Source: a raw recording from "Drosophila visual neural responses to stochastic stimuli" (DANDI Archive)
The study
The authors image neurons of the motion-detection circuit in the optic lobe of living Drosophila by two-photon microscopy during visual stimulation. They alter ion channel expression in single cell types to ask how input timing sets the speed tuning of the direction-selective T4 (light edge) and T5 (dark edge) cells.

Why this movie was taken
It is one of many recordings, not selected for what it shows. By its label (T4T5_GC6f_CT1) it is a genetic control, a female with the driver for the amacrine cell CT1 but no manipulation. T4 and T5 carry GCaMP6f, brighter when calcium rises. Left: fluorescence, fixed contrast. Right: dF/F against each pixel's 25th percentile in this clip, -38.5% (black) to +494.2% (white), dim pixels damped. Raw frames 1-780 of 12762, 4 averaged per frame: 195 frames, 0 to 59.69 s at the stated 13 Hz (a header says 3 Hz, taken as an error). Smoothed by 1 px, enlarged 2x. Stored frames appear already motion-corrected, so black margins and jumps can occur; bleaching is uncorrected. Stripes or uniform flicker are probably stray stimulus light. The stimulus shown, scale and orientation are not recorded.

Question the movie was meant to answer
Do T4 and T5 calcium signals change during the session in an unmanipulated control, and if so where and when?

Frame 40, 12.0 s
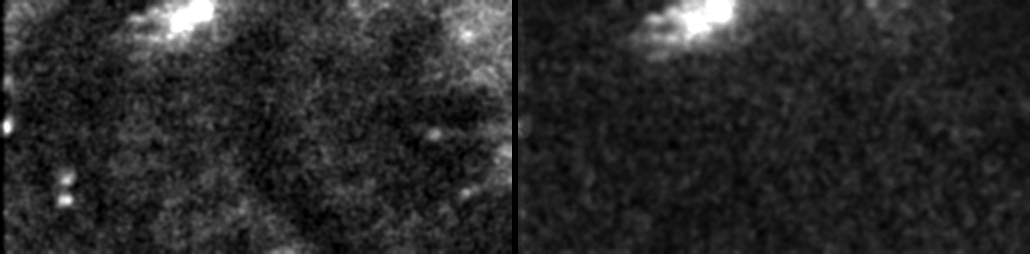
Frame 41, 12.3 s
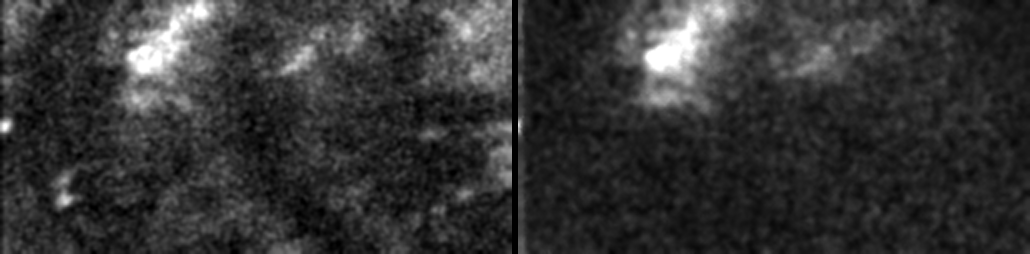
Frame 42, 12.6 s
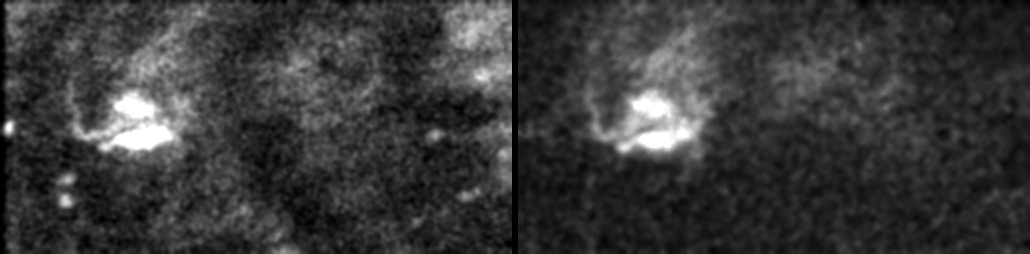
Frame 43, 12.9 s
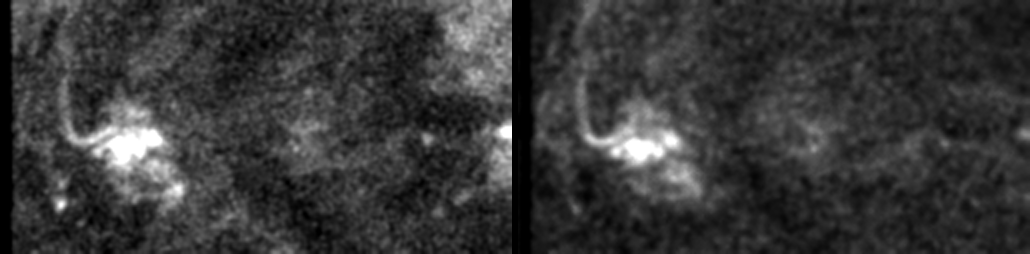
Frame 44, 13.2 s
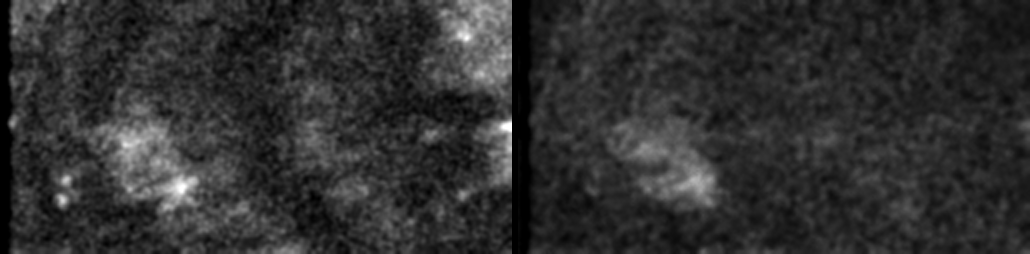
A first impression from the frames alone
Responses come late in the luminance ramp for inward sweeps and early for outward sweeps. Seen in frames and earlier notes: brightening lasts from about 8 to 13.5 s and the inward response comes at 12.0-13.8 s. Darkening lasts from 21.5 to 26 s and the inward response comes at 24.0-25.5 s. For the outward sweeps, brightening lasts from 33 to 38 s with the response at 33.2-35.7 s, and darkening from 46 to 50 s with the response at 46.2-47.7 s. Inference: if these columns view one side of the screen, an edge starting on the opposite side reaches them late and the reversed edge reaches them early. The mirrored timing is support for reversed edges that does not depend on the spatial path of activity. It argues against spontaneous waves and could locate the receptive fields without a stimulus file.

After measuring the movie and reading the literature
Reversed edges cross the eye's map mirror-timed
In one fly, motion cells respond in reverse order and at roughly mirror-image moments when the screen brightens or darkens a second time, as expected if the edge sweeps back the other way, and the bright half of this repeats in three other flies.

T4 and T5 cells lie in an ordered map of visual space and fire when a light or dark edge crosses their small patch of it. The first reader saw that, during two slow brightenings and two darkenings, activity came late in the first of each pair and early in the second, and inferred that the edge had reversed.

What cannot be tested comes first. There is no stimulus record, later repeats are not in the clip, and each sweep occurs once.

In the main movie 4 of 4 sweeps fit. Activity moves down in the inward sweeps and up in the outward ones, at about 0.90 and 0.87 of the ramp inward and 0.32 and 0.38 outward.

The sharper test goes position by position: places reached late by one edge must be reached early by the reversed edge. Bands give slopes of -1.10 (13 of 14 bands) and -1.26 (11 of 14). With no chosen region, blocks give -1.00 (n=87) and -0.88 (n=27). The same method returns +0.83 and +0.91 for sweeps of supposedly equal direction, so it can tell the cases apart. The two bright sweeps favour different strips of the lobula plate, as known direction layers predict (PMC5582866).

Bright mirroring repeats in 3 of 5 other flies opened, one of them weaker without a chosen region (rec_15982267: -0.89 in bands, -0.55 in blocks). One fly, rec_15982202, has the order swapped, early then late, though its peak-time slope is only -0.37. rec_15982448 was untestable: 3 blocks respond twice. rec_15982848, badly broken by motion, gave +0.92 from 10 blocks. Dark mirroring repeats in 1 of 5, from 6 bands; the rest have too few dark responses. The equal-direction control failed in two small cases outside the main movie.

Fractions sum to 0.92-1.36 rather than one. A fixed delay plus uncertain ramp edges would explain this. The stray light's shape alone does not reveal the reversal.

Averaging to 0.31 s and the baseline step cannot reverse an order of events, and registration shifts are small against the travel in the main movie.

So reversal is well supported here by neural timing, while the stimulus, the part of the screen viewed and the layer names remain inferred. The source paper could not be opened. The nearest paper opened, PMC8769539, already describes retinotopic T4/T5 terminals driven by edges in several directions. The biology is ordinary; what is left is a modest way to recover stimulus direction from archived data.

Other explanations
Spontaneous or intrinsic waves: not expected to lock to ramps and to shared times in different flies; about 1%. Slow, unlocked activity does exist in rec_15982448, so the argument covers only the sweeps measured.

Same edge direction twice: predicts slope +1 and the same layer. The control pairs show that the test can return +0.8 to +0.9, and the bright and dark pairs return -0.88 to -1.26; about 1%.

Overall luminance rather than edge position: predicts one phase everywhere; latencies vary by about 1 s along the map; about 1%.

Stray light contaminating latencies: the 30th percentile of each frame was subtracted; responses mostly exceed 40% dF/F after subtraction in the main movie, and stray light alone cannot produce a travelling order; about 1%.

Motion or registration: small shifts and black margins exist, but activity travels across the frame in opposite directions while fixed bright spots stay; under 1% for the main movie, but it does spoil rec_15982848.

Oblique rather than exactly opposite directions: not excluded; about 3%.

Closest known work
Nearest: PMC8769539 (opened, keyword passages). GCaMP6f in T4/T5 terminals of the lobula plate, ON and OFF edges in several directions, retinotopic organisation, receptive-field centres mapped on the screen. Same: cells, indicator, kind of stimulus, map. Differs: no passage seen used stray light as a clock or a mirrored-latency test.

PMC5582866 (opened, keyword passages): T4/T5 subtypes project to four layers by preferred direction; selectivity about 0.8 for ON and OFF edges. Same: opposite directions drive different layers. Differs: no timing against stray light in the passages read.

PMC13211874 (opened, keyword passages): ON and OFF edges in eight directions, aligned receptive fields; other question.

Using opposite sweeps to cancel delay is, from memory, standard in cortical mapping; one search returned no such paper, so this is a lead only. Left as new: at most the re-analysis trick.

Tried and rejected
Time reversal of the stray-light profile as an activity-independent test: inconclusive (bright pair, other2 = rec_15983088: reversed rms 0.059 against same 0.069; other6 = rec_15982202: 0.127 against 0.078, the wrong way).

Fractions summing to one: only roughly met, 0.92-1.36.

Whole-frame version without chosen regions: held in the main movie, rec_15983088 and rec_15982202, weakened in rec_15982267, opposite sign in motion-broken rec_15982848.

Dark pair in rec_15983088: bright-out with dark-out slope -1.01 (n=7), where +1 was expected; few responding blocks and late dark medians suggest these are not edge responses, but it counts against a clean control there. Bright-in with dark-in in rec_15982848: -0.42 (n=31), also unexpected.

ON versus OFF sums (6.16 against 5.10 s): depend on hand-read ramp starts, not interpreted.

Could the processing have produced it? Averaging 4 raw frames limits timing to 0.31 s, too coarse for delays but smaller than the roughly 1 s spread of latencies. The dF/F baseline and 2x enlargement are the same for all sweeps and cannot reverse an order. The excerpt (780 of 12762 raw frames) limits repeats and cuts off the third brightening.

